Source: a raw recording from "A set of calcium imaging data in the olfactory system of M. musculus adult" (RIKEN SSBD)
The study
In vivo two-photon GCaMP calcium imaging of sensory neurons, their axon terminals in olfactory bulb glomeruli, and mitral/tufted cells in adult mice, comparing activity under different nasal airflow and during odors at several dilutions.

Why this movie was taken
It is one recording of many, in the condition amyl acetate 1:100000 with continuous nasal airflow in place of sniff pulses; a companion recording has periodic airflow, one artificial sniff per 0.6 s. Odor, dilution and airflow are inferred from file labels. It shows mitral/tufted cells, inferred to be dendrites in glomeruli; the GCaMP variant is not recorded. Both panels show the same 509 x 24 µm strip (0.66 µm per pixel, enlarged 3x). Top: fluorescence in gray, fixed contrast, lightly smoothed. Bottom: dF/F against the mean of 41-46 s, blurred by 4 µm: black no change, red +30%, yellow +80%, white +150% or more, blue -25%, cyan -50%. There are 188 frames, 0.106 s apart, each the mean of 3 scans, covering 41.0-60.8 s of a 315 s recording. Stimulus times are not recorded; the first of six odor presentations is inferred to start at about 48 s, and the odor may be pulsed. Motion and bleaching are not corrected, and detector offset is not subtracted.

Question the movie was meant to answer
Does the calcium signal along this strip change around the inferred odor time under continuous airflow, and if so where, when and in which direction?

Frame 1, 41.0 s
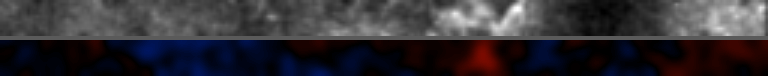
Mitral and tufted cells are the output neurons of the olfactory bulb, and this strip probably crosses their dendritic tufts inside glomeruli. In the mouse, each glomerulus collects axons from sensory neurons expressing one odorant receptor. These axons release glutamate onto the tufts, while periglomerular and other interneurons inhibit both sides of the synapse. Depolarization and spikes admit calcium, which GCaMP reports with some lag. Sniffing normally packages odor input into bursts, and airflow alone can drive some sensory neurons, patterned or not, to a degree that differs between glomeruli [PMC13116878]. Continuous flow removes that imposed rhythm, so the experiment asks whether dilute amyl acetate still excites or suppresses these dendrites.

The cells are now in their pre-odor state, about 7 s before the inferred onset. A brightly labelled, convoluted patch about 60 µm wide, a plausible glomerular tuft, is separated by a dim gap, perhaps sparsely labelled tissue or a vessel, from another bright patch at the strip's end. Dimmer, fine-textured neuropil fills the long stretch on the other side. Part of the first bright patch sits roughly 10-15% above its baseline mean, the end patch is about 4% raised, and one stretch of dim neuropil is about 5% low. This frame belongs to the baseline window, so these differences probably reflect spontaneous activity, noise or slight tissue movement. Resting brightness also depends on GCaMP expression and dendrite density, so it does not rank activity.

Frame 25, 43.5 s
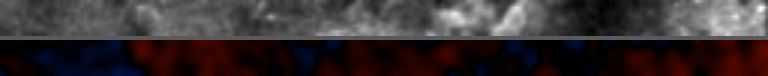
Mitral and tufted dendrites in one stretch of the long neuropil probably fire a brief spontaneous burst about 5 s before the inferred odor. A domain about 60 µm wide, plausibly one glomerulus, goes from 5% below its mean at 42.7 s to about 17% above it at 42.9 s, then returns to baseline by 43.1 s. The rise fills the domain and stops at its dim borders, as expected when cells sharing one tuft receive common input. A curved process at its border stands out again, weakly, at 43.5 s.

The end patch flickers separately, with rises of about 7-11% at 41.5, 42.1 and 43.2 s, perhaps small volleys. In the first bright patch the rise seen at 41.0 s had largely gone by 41.4 s and returned weakly at 42.7 s. Its small gains and losses lie side by side along bright folds, which fits slight tissue displacement better than firing.

Continuous airflow evokes no rhythm shared along the strip. In the companion recording with periodic airflow, the first bright patch and its neighbouring neuropil rise and fall by about 10% with every 0.6 s sniff before odor; here that modulation is about 1% or less. The imposed rhythm is therefore gone, while irregular, domain-specific activity remains.

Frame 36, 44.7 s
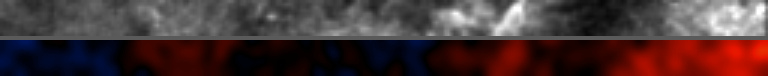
The mitral and tufted dendrites of the end patch brighten together more strongly than before, which could be a spontaneous burst shared across one glomerulus. The patch sits about 5-8% below its mean from 43.8 to 44.5 s, with one return to near its mean, then rises to about 23% above it at 44.7 s. A rise within about 0.1-0.2 s is fast but possible for GCaMP after a volley of spikes. Cells sharing a tuft receive common sensory input and can excite one another, so they can fire together without odor; airflow-driven sensory input is another possible trigger. At about 3 s before the inferred onset, an odor response is unlikely unless that timing is wrong.

Movement is a weaker rival. The first bright patch rises by about 8% and the neuropil domain that burst at 42.9 s by about 6%, so some shared change is possible, but the first patch's folds keep their place to within a fraction of a micrometre. A depth shift cannot be excluded.

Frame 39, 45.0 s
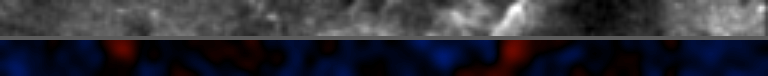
The mitral and tufted dendrites of the end patch lose their shared rise within about 0.3 s, so any burst here was short. The patch is still about 19% above its mean at 44.8 s, falls to about 7% by 44.9 s and sits about 4% below the mean by 45.0 s. This speed does not argue against firing: the burst in the long neuropil at 42.9 s faded just as fast, and in the companion recording of the same tissue a large odor-time signal halves in about 0.2 s. The indicator therefore reports falling calcium quickly, and the decay probably means that the dendrites stopped firing and cleared their calcium.

The rise also extended into the dim margin of the gap, which fits out-of-focus dendrites as well as a small depth shift. In the first patch, one oblique fold stays about 7% raised while its neighbours dip, probably residual displacement rather than selective firing. Nothing here suggests a sustained response before odor.

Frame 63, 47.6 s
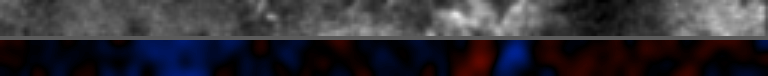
The mitral and tufted dendrites of the long-neuropil domain that burst at 42.9 s probably fire a second spontaneous burst together. At 45.4 s they rise by about 15% on average, up to 25% in places, over a width of roughly 50-60 µm, stopping near a dim border on each side. The texture brightens in place, without the paired gains and losses that mark displacement, so shared calcium entry explains this better than movement. The signal halves by 45.6 s and is at baseline by 45.7 s, which implies a short burst. Dips of about 6-8% at 46.3 and 47.6 s could reflect lower tonic firing or inhibition.

The end patch dips by about 11% at 45.9 s, rises about 12% at 46.4 s and 15% at 47.1 s, and is nearly back by 47.6 s. This recurrence supports intermittent firing there, although spread into the gap still allows a depth shift or out-of-focus light. By 47.6 s the first patch's oblique fold dims by about 10% as its neighbour brightens, probably displacement. No sustained response precedes the inferred odor onset.

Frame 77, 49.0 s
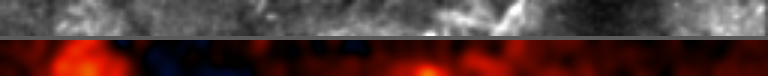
Mitral and tufted dendrites in one domain, about 40 µm wide and plausibly one glomerulus, begin a shared calcium rise that is probably the start of an odor response. The domain is about 2% low at 48.5 s, 4% up at 48.8 s, 12% up just before 49.0 s and 28% up at 49.0 s, with processes near 45%, about 1 s after the inferred onset. Fine processes brighten across it, and the rise stops at a dim border. The neighbouring domain that burst at 42.9 and 45.4 s stays near baseline. Such confinement fits glutamate release from one receptor's axons better than movement. In the companion recording with periodic airflow, the same domain also leads at this time, reaching nearly 100% above baseline, which makes coincidence with a spontaneous burst unlikely.

The first bright patch rises about 15% with it, and a small focus at its margin reaches about 35-50%, so a second group of dendrites is probably being recruited. A separate neuropil stretch rose about 7% at 48.1 s and was flat by 48.3 s, within ordinary flicker.

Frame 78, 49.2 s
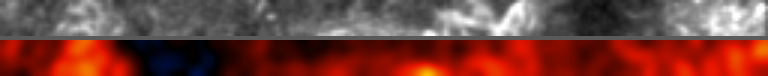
Mitral and tufted dendrites along most of the strip are now gaining calcium together, as expected if odor input is recruiting many glomeruli at once. The leading domain climbs from 28% to about 34%, and its upper part catches up. The end patch jumps from 5% to about 28% within about 0.1 s, the first bright patch reaches 23%, its marginal focus about 45% or more, and the dim neuropil beside it 16%. Almost four fifths of the strip is more than 10% above baseline, whereas earlier bursts filled less than a quarter. This extent sets the event apart from the spontaneous bursts. Differences in receptor sensitivity or odor access could explain the staggered onset.

The domain that burst at 42.9 and 45.4 s stays at baseline, so neither a uniform brightness change nor a simple depth shift explains the pattern. Its receptor may bind amyl acetate weakly, or lateral inhibition may hold it back; it also lags its neighbours by about 0.3 s in the periodic-airflow companion, so the delay is not a chance event. The dim gap brightens by about 16%, probably from out-of-focus dendrites.

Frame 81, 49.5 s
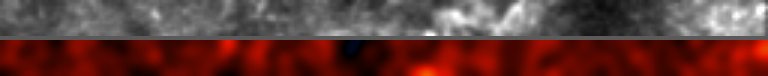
The mitral and tufted dendrites pass the first crest of the response, and calcium partly ebbs without yet returning to rest. The leading domain falls from 34% at 49.2 s to about 12% by 49.5 s. The end patch peaks later, at 46% near 49.3 s, with its edge near 75%, then drops to about 16%. These staggered peaks fit separate glomerular inputs better than one tissue shift. Firing probably slackens as sensory input wanes and periglomerular inhibition builds, and calcium is then cleared.

The domain that had stayed at baseline now joins, climbing from 0 to about 12% above it, so it is delayed rather than excluded, and lasting lateral inhibition is unlikely. Three quarters of the strip remains more than 10% raised, and the focus beside the first bright patch stays about 30-40% up. Such a broad elevation, half a second after onset, already differs from the confined bursts before odor.

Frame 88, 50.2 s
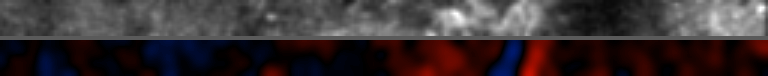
Mitral and tufted dendrites along the strip fire a second crest of the response, then fall back to rest, so the odor probably drives them in two pulses over about 1.1 s. The end patch sinks to about 8% at 49.6 s, rises to 34% at 49.9 s with its edge near 60%, and returns to about 4% by 50.2 s. The dim neuropil peaks with it at about 17%, the first patch at 18% and its marginal focus near 37%, and again about 85% of the strip exceeds 10%. The late-joining domain reaches its maximum of about 18%, whereas the leading domain manages only 12%, perhaps because its input adapts or is inhibited.

The two crests lie about 0.5-0.6 s apart here, and the periodic-airflow companion also answers with two crests about 0.6 s apart. Pulsed odor, breathing or circuit bursting could set that spacing under continuous flow; one pair does not establish a rhythm.

By 50.2 s the neuropil is at baseline, without clear inhibition, and the focus has faded to about 10-15%. The first patch's oblique fold pairs a loss with an adjacent gain, which fits a sideways tissue shift of about a third of a micrometre.

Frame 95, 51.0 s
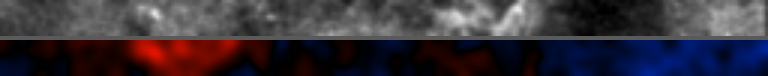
Mitral and tufted dendrites in the recurrently bursting domain of the long neuropil switch abruptly from a lull to a shared calcium rise, while the end patch falls quiet. The domain, about 60 µm wide, is the one that burst at 42.9 and 45.4 s. It sits about 6% low until 50.7 s, is 10% raised by 50.8 s and reaches 15%, with places near 28%, at 51.0 s. An oblique process stands out within it, and the rise stops near dim borders on both sides, so glomerular firing fits better than movement. It matches the pre-odor bursts in size and place, so spontaneous firing is the likelier cause, although a delayed effect of odor is not excluded.

The end patch stays about 5-9% low from 50.3 s onward. Less tonic firing or inhibition after the odor response might cause this. The gap darkens too, but it follows this patch in both directions at roughly half the strength, as out-of-focus light from the same dendrites would, so it does not by itself reveal a depth shift. The first patch's displacement largely subsides.

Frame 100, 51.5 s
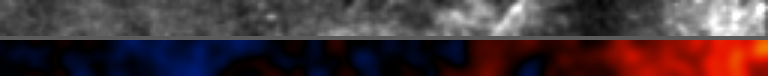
The mitral and tufted dendrites of the end patch probably fire another shared burst, recovering from their lull and overshooting baseline. The patch climbs from about 9% low at 51.0 s to near baseline by 51.2 s, jumps to 14% above it at 51.3 s, nearly pauses, then reaches about 28%, with a stronger edge, at 51.5 s. Its texture brightens in place, and stepwise growth would fit calcium from successive spike volleys adding up. The gap rises too, probably from out-of-focus dendrites.

The first patch and the long neuropil stay near baseline, so this is a local burst, unlike the strip-wide response of 49.0-50.1 s. About 1.6 s separates it from the peak at 49.9 s, so the 0.6 s spacing does not continue as a steady rhythm.

The long-neuropil domain loses its rise by 51.2 s and then dips about 5%. That brevity favours spontaneous firing over a delayed odor response. Lateral inhibition could make the two domains alternate, but one exchange cannot show it.

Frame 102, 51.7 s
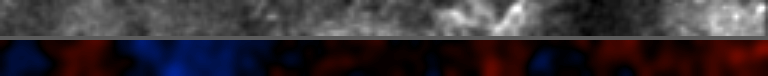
The mitral and tufted dendrites of the end patch end their burst without forming a plateau, so this is another brief episode and not a sustained odor response. The patch falls from about 28% above baseline at 51.5 s to 18% at 51.6 s and 6% at 51.7 s, dimming throughout. Falling input, probably helped by inhibition, could stop the spikes, and calcium is then cleared. The decay runs at about the same pace as the one that closed the odor response in this patch at 50.0-50.2 s, so no depth shift is needed to explain it; the gap settles in parallel.

The long-neuropil domain stays about 8% low as the end patch fades, which weakens simple alternation between them. Reduced tonic firing, inhibition or displacement could each keep it low. The domain that led the odor response rises by only about 5%, no more than flicker.

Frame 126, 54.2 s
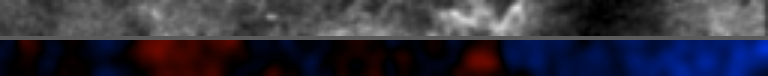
Mitral and tufted dendrites in the recurrently active long-neuropil domain probably fire two more weak bursts, while the end patch alternates between small rises and lulls. The domain goes from about 8% low at 51.7 s to 10% above baseline at 52.0 s, falls slightly low by 52.5 s, dips about 7% near 53.0 and 53.8 s and rises about 7% by 54.2 s. Repeated gains within the same borders suggest intermittent input to one glomerulus. Two such bursts came before odor, so these are not clearly evoked.

The end patch is about 10% up at 52.3 s, 10% low at 52.7 s, 9% up at 53.0 s, near baseline at 53.4 s and about 12% low at 53.8 and 54.2 s. Lower tonic firing or inhibition could reduce calcium; a depth shift remains possible, and the gap's parallel changes do not separate the two. The rise at 53.0 s argues against bleaching alone. Both domains are low at 53.8 s, which further weakens alternation. Some 6 s after the inferred onset, neither holds a plateau.

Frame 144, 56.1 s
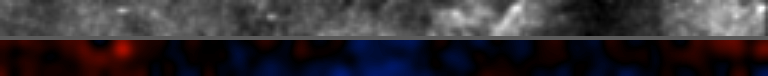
Mitral and tufted dendrites in the recurrently active long-neuropil domain probably fire one more weak burst. The domain drops from about 7% above baseline to slightly below by 54.6 s and 7% low at 54.9 s, rises to about 11%, near 20% in places, at 55.2 s within the same borders, and is back at baseline by 55.4 s. The same oblique process stands out at 54.2 and 55.2 s, while the end patch is about 10-12% low both times. A tilt could bring one into focus and move the other out, but the domain also burst at 42.9 and 45.4 s with the end patch close to rest, and both are low at 54.9 s, so the two are not tied together. Local firing explains the domain better.

The end patch reaches about 11% just before 56.1 s and settles near 3%, and the domain that led the odor response rises about 6%, both within flicker. Two small foci of about 20%, in the end patch at 55.4-55.5 s and in the far neuropil at 56.1 s, could be local dendritic calcium, a process entering focus or noise. No sustained odor response appears.

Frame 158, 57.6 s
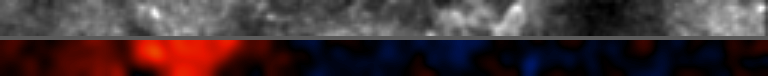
The mitral and tufted dendrites of the recurrently active long-neuropil domain probably fire their strongest shared burst so far. They rise weakly, by about 13%, at 56.4 s, sit slightly low by 56.7 s and stay about 6-8% low through 57.4 s. By 57.6 s the whole domain, about 60 µm wide, is about 26% up, brightest along its familiar process.

The first bright patch keeps its folds in place while this happens, and the end patch sits at baseline. This favours calcium entry over tilt, although the end patch was about 8% low at 56.4 s and 12% up at 57.4 s. The adjoining domain that led the odor response also rises, by about 11%, perhaps from shared input or out-of-focus light.

This burst comes nearly 10 s after the inferred onset and is larger than the 15-17% bursts before odor. Spontaneous firing remains the simplest explanation, because the place and form match those earlier bursts; its decay is not yet seen.

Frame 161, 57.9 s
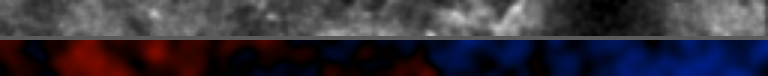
The mitral and tufted dendrites of the recurrently active long-neuropil domain end their shared burst with a graded decay, which strengthens the case for calcium entry. The domain peaks at about 29% above baseline at 57.7 s, with its familiar process near 50%, then falls to 15% at 57.8 s and 6% by 57.9 s. The process fades last. A short peak followed by loss over about 0.2 s fits firing that stops and calcium that is cleared, at the same pace as the earlier bursts here. The adjoining domain stays about 11% up as this one fades, so out-of-focus light from the burst cannot explain its rise; it may have its own weak input.

The end patch turns about 7% low at 57.7 s and 9% low by 57.9 s while the burst dies, and the gap and first bright patch dim by about 5%. A tilt linking the end patch to the burst should have reversed with it. Lower tonic firing or a broader depth shift could each explain the dimming, and selective inhibition is not shown.

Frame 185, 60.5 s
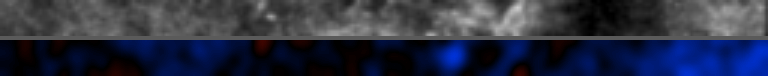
The mitral and tufted dendrites of the recurrently active long-neuropil domain probably fire two more shared bursts of equal size. They rise from about 6% low to 17% above baseline at 58.5 s, return to baseline by 58.8 s, sit slightly low at 59.2 s and reach about 16% at 59.6 s, across about 60 µm each time. By 60.1 s the domain is back at baseline. The adjoining domain stays near baseline during both, supporting separate glomerular inputs. The end patch is near baseline or only slightly low at both peaks, which argues against tilt.

Successive rises about 0.7 and 1.2 s apart hint at more frequent firing, but they are irregular and the same size as the pre-odor bursts, so a late odor effect is only a guess.

The end patch swings more slowly, about 15% low at 58.2 s, 13% up at 60.0 s and 15% low again at 60.5 s, when the first patch has a local loss and the gap dims. Lower tonic firing and tissue displacement both remain possible. About 12 s after the inferred onset, no domain holds a sustained response.

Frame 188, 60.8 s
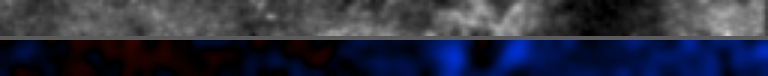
The mitral and tufted dendrites end the recording close to rest, with no new glomerular burst and no late sustained odor response. The long neuropil stays within about 4% of baseline from 60.6 to 60.8 s; the recurrently active domain is only about 3% up, unlike its coherent burst at 59.6 s.

The end patch recovers from about 15% low to 7-9% low, while the first bright patch develops losses of about 15% on both sides of a fold that stays near baseline. Local tissue distortion is a likely cause; a uniform depth shift fits less well. The end patch has drifted down by about 5% over the recording while the long-neuropil domains have not, so bleaching alone does not explain its deficit, and selective inhibition is not shown.

Over this movie, continuous airflow leaves irregular, domain-specific bursts, two of them clear before odor. The strip-wide rise at 49.0-50.1 s stands apart from all of these: it reaches most of the strip at once, and the same tissue responds at the same time in the periodic-airflow recording. It is very probably the odor response, although the stimulus times are not recorded.

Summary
In the olfactory bulb, sensory axons release glutamate onto mitral and tufted dendrites within glomeruli, while local interneurons restrain both partners. Depolarization and spikes admit calcium, which GCaMP reports with some lag. Before odor, one long-neuropil domain about 60 µm wide, plausibly a glomerulus, burst alone at 42.9 and 45.4 s (about 15-17%), and the end patch rose at 44.7 and 47.1 s, probably by firing. From 49.0 s a second domain rose, and within 0.2 s most of the strip followed. The response came as two crests, near 49.2 and 49.9 s, and ended by 50.2 s. The recurrently active domain joined late, at 49.4-49.9 s. Afterwards activity returned to local bursts: that domain at 51.0, 57.7, 58.5 and 59.6 s, strongest (29%) at 57.7 s, and the end patch at 51.5 s (28%). Falling input and inhibition probably ended the bursts; the signal halved in about 0.1-0.2 s, as in the companion recording, so such decays fit calcium clearance. By 60.8 s no domain held a rise, while parts of the bright patches and the gap sat low, from lower tonic firing or displacement; bleaching alone is unlikely, as the long neuropil did not fade.

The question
Yes, very probably. Calcium rises around the inferred odor time, starting about 1 s after the inferred onset and lasting about 1.1 s. At its height about 80-85% of the strip is more than 10% above baseline, against less than a quarter at any other time. The leading domain peaks at 34% (49.2 s), the end patch at 46% and 34%, the first bright patch at 24% and the dim neuropil at 17-19%. The recurrently active domain starts about 0.3-0.4 s later and reaches 18%. Direction is upward; no convincing suppression follows. In the companion recording with periodic airflow the same tissue responds at the same time, more strongly (the same leading domain to about 100%), and again in two crests. It also shows a sniff-locked rhythm of about 10% before odor that is absent here. One trial of each, without stimulus times, cannot show that airflow causes the difference in size; the other presentations would be needed.

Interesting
1. One long-neuropil domain bursts repeatedly within the same borders, before and after odor, without a steady interval. Its mitral and tufted cells may burst intrinsically or share ongoing or airflow-driven sensory input. I am fairly confident of shared activity, unsure of its cause. Stopping the airflow, or blocking glutamate receptors locally, would separate these.

2. The same domain answers late to odor in both airflow conditions, about 0.3 s after its neighbours. A less sensitive receptor or early inhibition could delay it. Confidence is moderate for the delay, low for the cause; imaging its sensory axon terminals, or blocking GABA receptors, would test it.

3. The response has two crests about 0.5-0.6 s apart although the airflow is continuous. Pulsed odor, breathing or circuit bursting could produce them. Confidence is low, with one pair; recording respiration and odor-valve times would decide.

